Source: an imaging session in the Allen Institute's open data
# The rewarded neuron gained no strength while its neighbours changed

For 43 minutes, one neuron in a mouse's motor cortex controlled the approach of a water port. The task twice became harder, and twice the mouse's success recovered. It looks like a neuron being trained, but this cell gained no lasting strength. It mostly waited until the port was almost within reach, then burst as the mouse began to lick.

The large changes happened in cells that had no control over the port. Two early partners of the rewarded neuron stopped bursting with it. About 26 minutes in, a quiet cell joined in and came to respond as strongly as the rewarded neuron itself. Through all this the main bout of licking changed only modestly.

## The circuit and the task

Layer 2/3 of motor cortex combines sensory, thalamic and local input and passes the result to the deeper neurons that influence movement. A brain-computer interface lets an experimenter make reward depend on just one of these cells, the conditioned neuron. In a published version of this task, conditioned neurons roughly doubled their activity within 40 trials, while most neighbours changed little (Daie and colleagues, 2026, bioRxiv preprint).

Here, 34 hand-picked cells were imaged 150 µm deep in the primary motor cortex of a four-month-old male mouse, water-restricted for seven weeks. Their calcium-dependent fluorescence is a slow proxy for firing, and responses below are percentages above resting brightness. The cell types and the mouse's training history are unknown. It belonged to a Cas9-expressing line, but no gene edit is recorded.

After 104 seconds of rest, the mouse performed 211 trials. Each began with a tone. The port then advanced at a speed set by how far the conditioned neuron's brightness exceeded a threshold. If it covered 7 mm within 10 seconds, a lick released water. Otherwise it stopped short and later withdrew. Trials were separated by at least three seconds, and after a success the next also waited for the neuron to fall briefly quiet. The port arrived on 174 trials, after a median of 7.4 seconds, and the mouse collected water on 173. Around trials 12 and 62, the gain that converts brightness to speed was cut by about a fifth.

## The conditioned neuron waits for the port

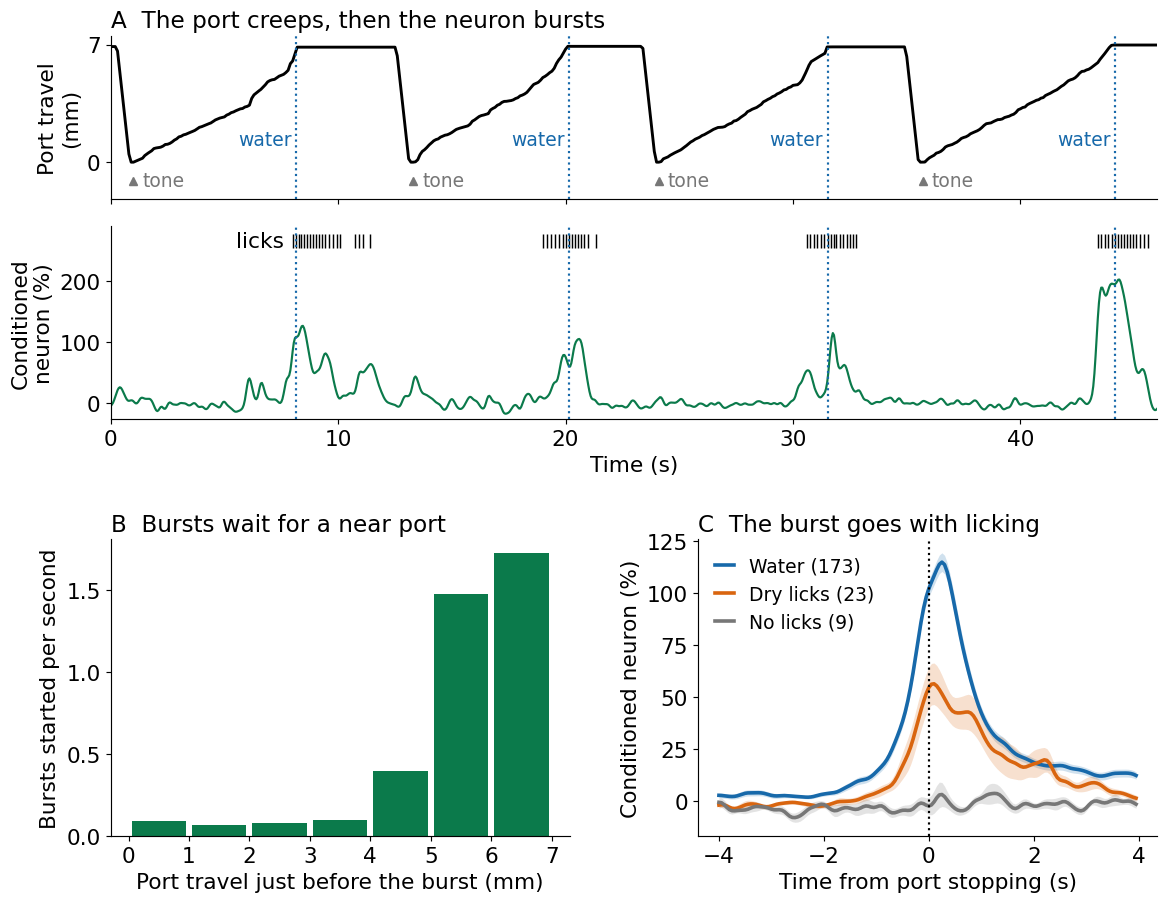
The conditioned neuron did little after the tone. While the port was more than 3 mm from its goal, the cell started 0.08 bursts per second, a burst being a rise of at least 30%. Within the last 2 mm, it started 1.5 per second, about 18 times as many.

Distance mattered more than elapsed time. Between five and seven seconds after the tone, the rate was still 0.08 per second with a distant port and 1.8 with a near one. Port position also predicted bursts on held-out trials better than time did, and adding time improved the prediction very little.

The burst accompanied the start of licking. The tongue first touched the port about 1.4 mm before the end of its travel, and the neuron reached half its peak about 0.1 seconds before that touch. It peaked at 115%, a quarter of a second after the port had arrived. Of all its burst fluorescence, 73% came after the port had stopped or between trials, when it could no longer advance it.

Water was not needed. On 23 failed trials the mouse licked the stalled, dry port at least three times, and the cell gave about half its usual response. The smaller size need not reflect the missing water, since a weak burst itself makes failure more likely. On nine failures without any lick, the cell stayed flat. Renewed bouts of licking between trials also raised its activity.

The likely mechanism is a loop that runs through the animal. The mouse senses the port coming close and starts to go for it. That action recruits the neuron, which pulls the port in faster. The cell may be concerned with the tongue, or with a paw or postural movement made at the same moment. Licking was the only body movement examined.

## Success recovered without a lasting gain in activity

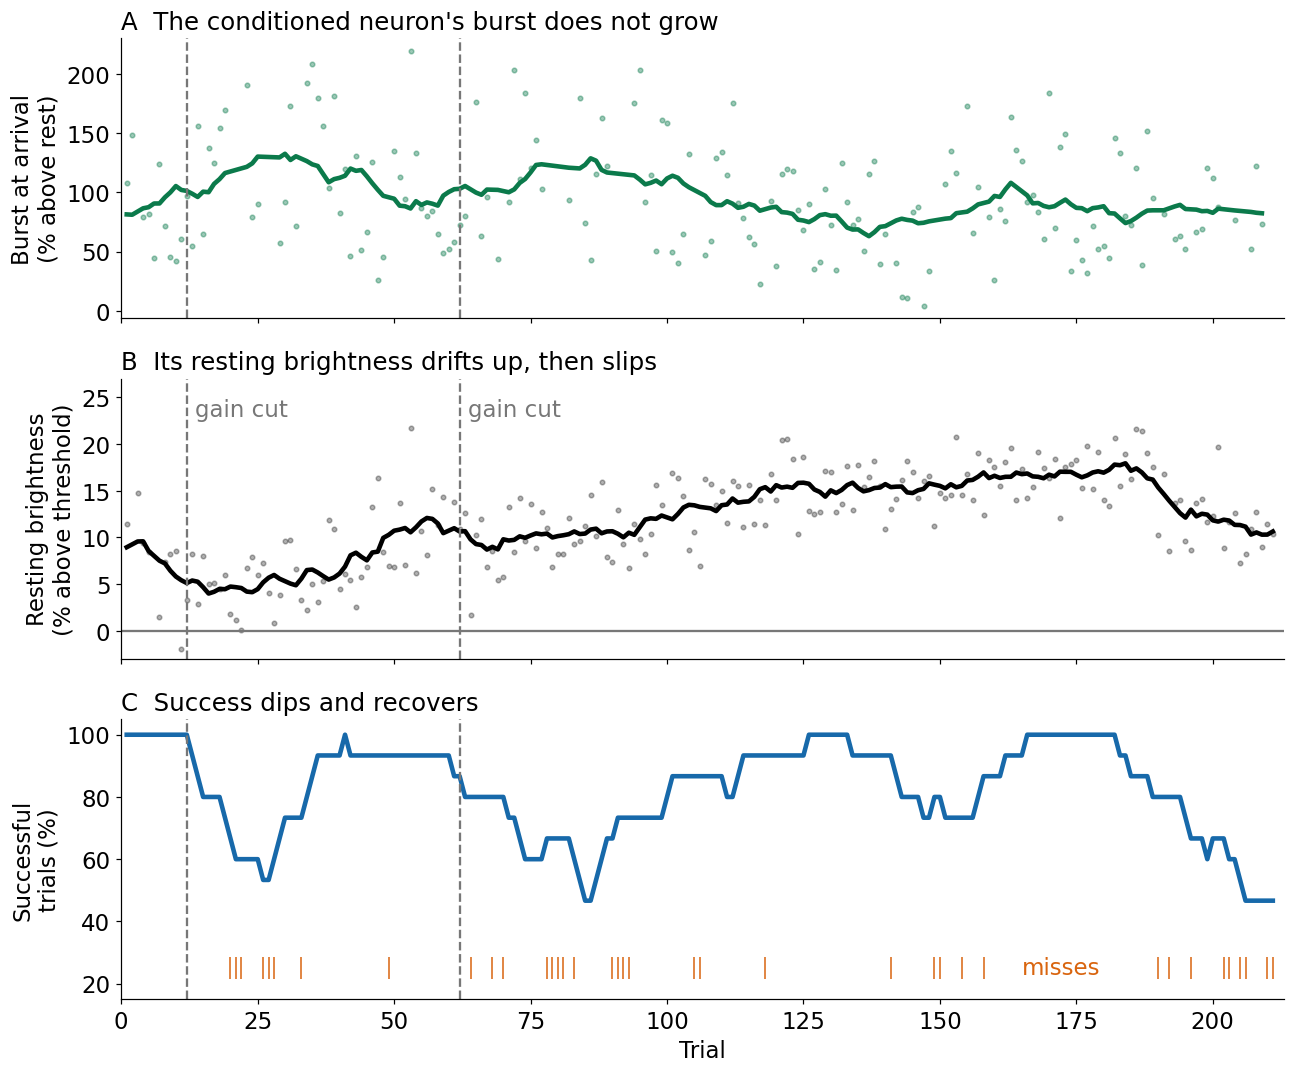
Something else had to bring the port close. The threshold lay slightly below the cell's resting brightness, so resting fluorescence and its noise moved the port too. Between bursts it crept at 0.67 mm per second, almost the 0.70 needed to finish in time. Bursts raised the speed to 2.5 mm per second, but supplied only about a third of the total travel.

After the second gain cut, success fell to 20 of 30 trials. It later reached 69 of 75. Yet the burst at arrival averaged 106% over the first 50 rewarded trials and 91% over the last 50. Activity in the final second of approach fell from 50% to 38%.

What rose was resting brightness, by 8% between the same early and late trials. This was probably optical drift, since 32 of the 34 cells brightened, by a median of 9%. The drift was enough to matter. During the later run of successes it supported a creep of 0.71 mm per second, where the brightness just after the second cut would have given 0.55. Near the end, the image slid about 3 µm, the cell dimmed by 6%, and success fell to 13 of 21. Waning thirst may also have contributed to that decline.

There were signs of passing adjustment. On successful trials the burst swelled for a while after each cut, although the part before arrival stayed the same at first. During the first recovery, the cell also spent more time bursting while the port was far away, 9% against 3% just before. The same happened as the second recovery began, with a rise from 3% to 7%. Neither increase lasted, and in the later run of successes the figure was again 3%.

One interpretation is that the circuit had little to learn. Waiting and then licking usually worked, so there was little pressure to activate the neuron earlier.

## The local sequence runs with or without water

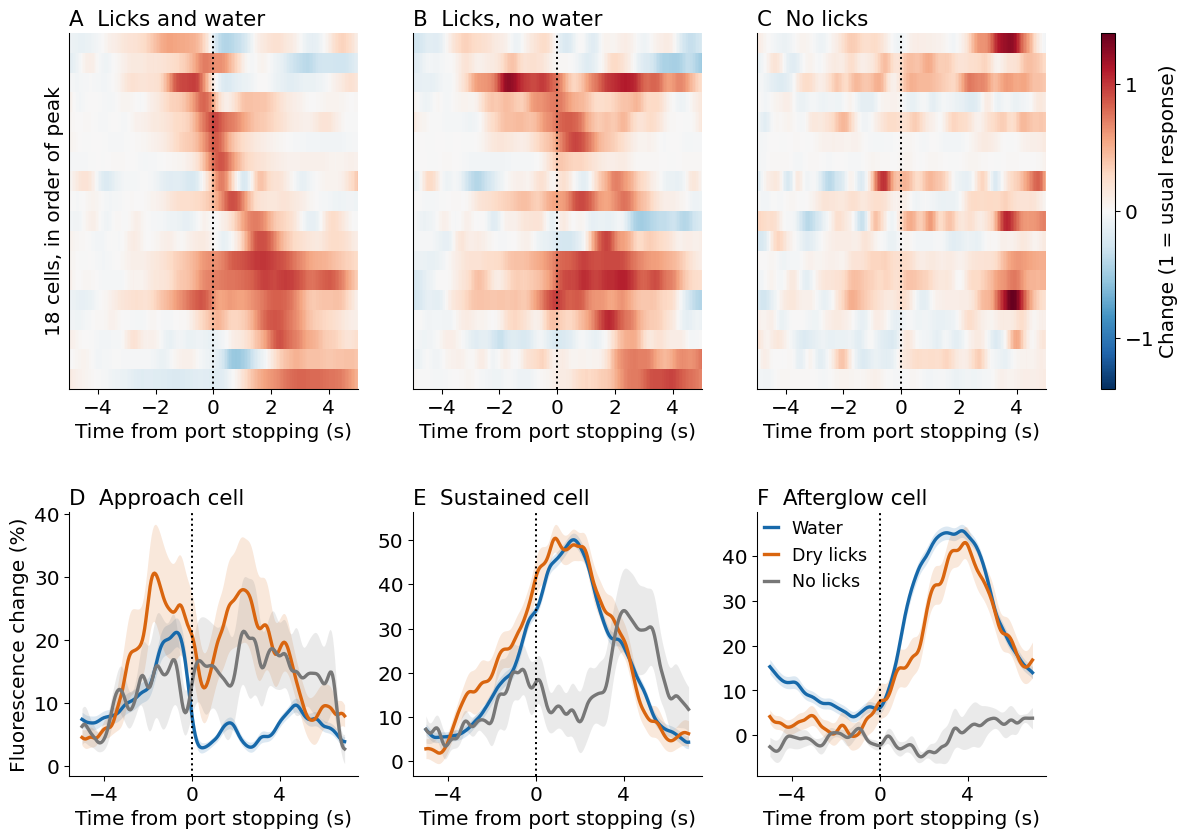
Nearly every trace changed around arrival, but licking also moves the brain and brightens the surrounding tissue. Eighteen of the 34 cells kept a modulation of at least 10% once these shared effects were discounted, more than shuffled trial times produced. The remaining 16 cannot be confidently classed.

Averaged over the session, the 18 cells peaked in sequence, from about 1.7 seconds before arrival to 3.8 seconds after. Their order was similar on alternate trials, with a rank correlation of 0.84. Four peaked during the approach. Others burst with the early licks, stayed active throughout the bout, or peaked after it. Fourteen peaked after the port had arrived. No cell gave a reliable brisk rise to the tone, although two responded around the port's withdrawal just before it.

Such late activity could easily be mistaken for a reward signal, but the failed trials argue against that. When the mouse licked a dry port, the conditioned neuron's 17 responsive neighbours produced much the same pattern (correlation 0.77) at roughly its usual size. This happened with only about half as many licks, a median of 7 against 13. When the mouse did not lick, the pattern was essentially absent (correlation 0.06). On those nine trials, however, the port had stalled farther away, 1.9 mm short against 1.0, and five came near the end, when thirst may have waned.

On failed trials, one sustained cell behaved almost like a switch. It stayed below 13% on nine and exceeded 40% on 27, with only one trial in between. All nine quiet trials had few licks or none.

The sequence therefore seems to follow the attempt to drink, and to run largely to completion once begun. It could arise from local recurrent connections, or be supplied by circuits that organise the stages of the action. These recordings cannot distinguish the two.

## Two cells follow the aftermath of an attempt

Outcome did matter to a few cells. One, the approach cell in the figure above, became active as the port neared and dropped sharply at arrival. After water, it produced a large event within the next three seconds on only 12 of 173 trials (7%). After dry licking, it did so on 9 of 23 (39%). It also did so on three of the nine failures without licks.

This cell might report missing reward. A simpler guess, since it was also active before ordinary successes, is that it accompanies waiting or straining for a nearby port. Water ends that state, and a stalled port prolongs it.

Another cell behaved like an afterglow. On all 120 rewarded trials after the second gain cut, it entered a high state, typically from 0.8 to 5.3 seconds after arrival. That outlasted the licking by nearly four seconds and usually carried into the next trial. The time it ended bore little relation to the time of the next tone (rank correlation 0.14), though that varied only slightly. It rose after dry licking too, somewhat more slowly, and stayed flat after failures without licks.

This cell thus carried a trace of the recent attempt for several seconds, whether or not it paid. Sustained input, continued mouth movements and slow calcium clearance could each contribute. Nothing here shows that the mouse used the trace as a memory.

## Similar licking recruits a changing set of cells

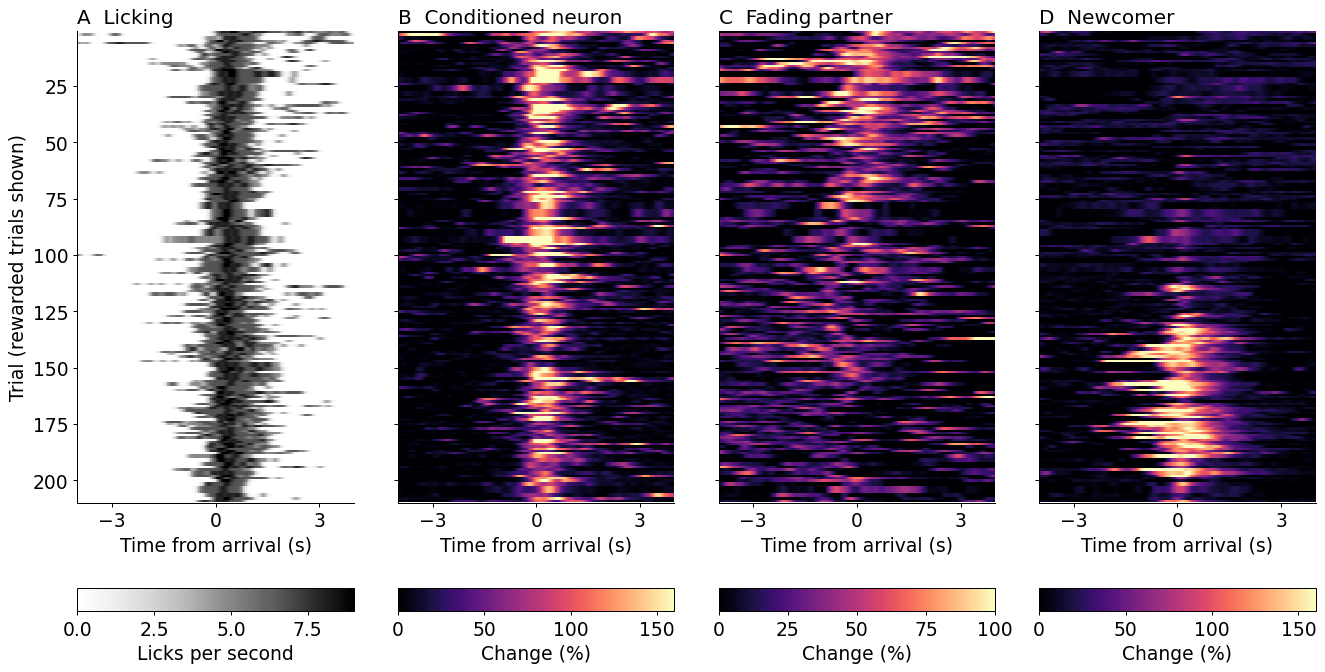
The main bout of licking was much the same early and late. The first and last 50 rewarded trials had 13.5 and 13.4 licks around arrival, at 6.8 and 7.1 licks per second. First contact preceded arrival by 0.36 and 0.33 seconds. The mouse did largely give up its extra licks more than two seconds after arrival, which occurred on 28 of the early trials and 8 of the late ones.

The neural pattern around the bout was much less steady. Separate sets of trials within the early period gave patterns that correlated at 0.84, and within the late period at 0.94. Between early and late, the correlation was only 0.4 to 0.5.

Two cells that initially burst with the conditioned neuron largely withdrew. Their responses at arrival fell from 54% to 10% and from 35% to 5%. The first, shown in the figure, had tracked the conditioned neuron closely at rest, with a correlation of 0.69. This fell to 0.37 early in the task and to about zero late. Neither cell was lost from view. The first cell's largest events while waiting for the port shrank by about a third, and the second's stayed the same size, 85% early and 83% late.

Other cells strengthened. The sustained cell's response grew from about 30% to 60%, and another went from a slight dip to a 40% rise. Changes in opposite directions are hard to explain by overall bleaching or a single change in response gain. The image did slide about 4 µm between the two periods, which could favour some cells over others. But both partners had already lost at least half their response by about trial 100, when it had moved little more than 1 µm.

Synapses may have changed, but so may thirst, arousal or posture. Movement-related activity is widespread in the mouse brain and especially strong in motor regions (Wang and colleagues, 2025, Nature Neuroscience). A mouse that gradually stops bracing with a paw could keep the same lick rhythm while recruiting different cortical cells.

## A newcomer joins within a few minutes

The most striking change belonged to a single cell. Through trial 113, its response around arrival averaged 14%, and exceeded 50% on only one of 90 rewarded trials. It responded strongly on trials 114 to 116, then lapsed for nine trials. At about trial 130 the response took hold. From trials 131 to 190 it exceeded 50% on 51 of 54 rewarded trials and averaged 109%.

The response then spread earlier in time. The first 11 strong responses began a median of 0.2 seconds after the tongue's first contact. The next 46 began 0.3 seconds before contact. The newcomer also responded on seven of eight dry-lick trials in this part of the session. It weakened again over the last 20 trials, to 66%. Licking followed a similar course on a small scale, rising from 12.6 to 14.3 licks per trial as the cell joined and falling to 11.4 at the end.

No task rule changed at its recruitment, and the last gain cut lay about 14 minutes in the past. The cell had probably not just drifted into view, since it had already produced occasional brief events as large as 130%. Across the main transition, the average image position moved sideways by less than a micrometre and the cell's resting brightness changed by about 5%. However, the image slid about 2 µm and the estimated focus became steadier some ten trials before the first strong responses, so an overlapping second cell cannot be excluded.

The newcomer did not appear to help the conditioned neuron. Trials with larger newcomer responses had smaller conditioned bursts (rank correlation −0.56). That need not mean inhibition. A weak conditioned burst prolongs the final approach, and the relation became weak and inconclusive once approach time, licking and image motion were taken into account.

In the hippocampus, a large calcium event can rapidly establish a new response that then appears earlier than the event that induced it. This is attributed to behavioural-timescale synaptic plasticity, which strengthens inputs active in the preceding seconds (Dorian and colleagues, 2026, Nature Communications). The newcomer's rapid recruitment and earlier onset resemble that process. Its false start and later weakening fit less well. Steadily growing input crossing the cell's firing threshold, or a newly adopted movement, would also explain it.

## Part of the organisation was present at rest

Before the day's first trial, the conditioned neuron produced four large bursts in 104 seconds. They peaked at 125% to 297%, compared with a median peak of 133% on rewarded trials. Its bursts were already as large as those the task later drew from it.

Its neighbours' activity around those resting bursts resembled the sequence in early trials. The correlation was 0.44, higher than at any shifted alignment, and three of the four bursts contributed. The resting pattern had features of the late sequence too, with a correlation of roughly 0.3 that depended strongly on the span of time compared. The two partners joined in, as they did early in the task. The sustained cell rose and the afterglow cell followed, about as strongly as they did late. The newcomer barely responded.

With so few events this is only suggestive, but much of the sequence seems able to run outside the task. The resting bursts may themselves have accompanied unrecorded movements, and earlier training may have shaped them.

Some partnerships held across conditions. Three pairs of cells correlated at 0.54 to 0.63 at rest and 0.55 to 0.71 while waiting for the port, when the typical pair was near 0.1. One of these pairs was the two cells that withdrew from the conditioned neuron, so they appear to have left as a unit. Common input or selective local connections could maintain such small groups. Across all 153 pairs of responsive cells, coupling at rest predicted shared trial-to-trial fluctuation during the task, with a correlation of 0.52. Weakly active cells showed much the same relation (about 0.4), so shared background and brain motion may supply part of it.

In this one mouse, then, the interface drew on a burst that the neuron already possessed and that came with going for the port. Small groups of cells kept fluctuating together while their part in the action changed within minutes. The largest change of all occurred in a cell on which reward did not depend.

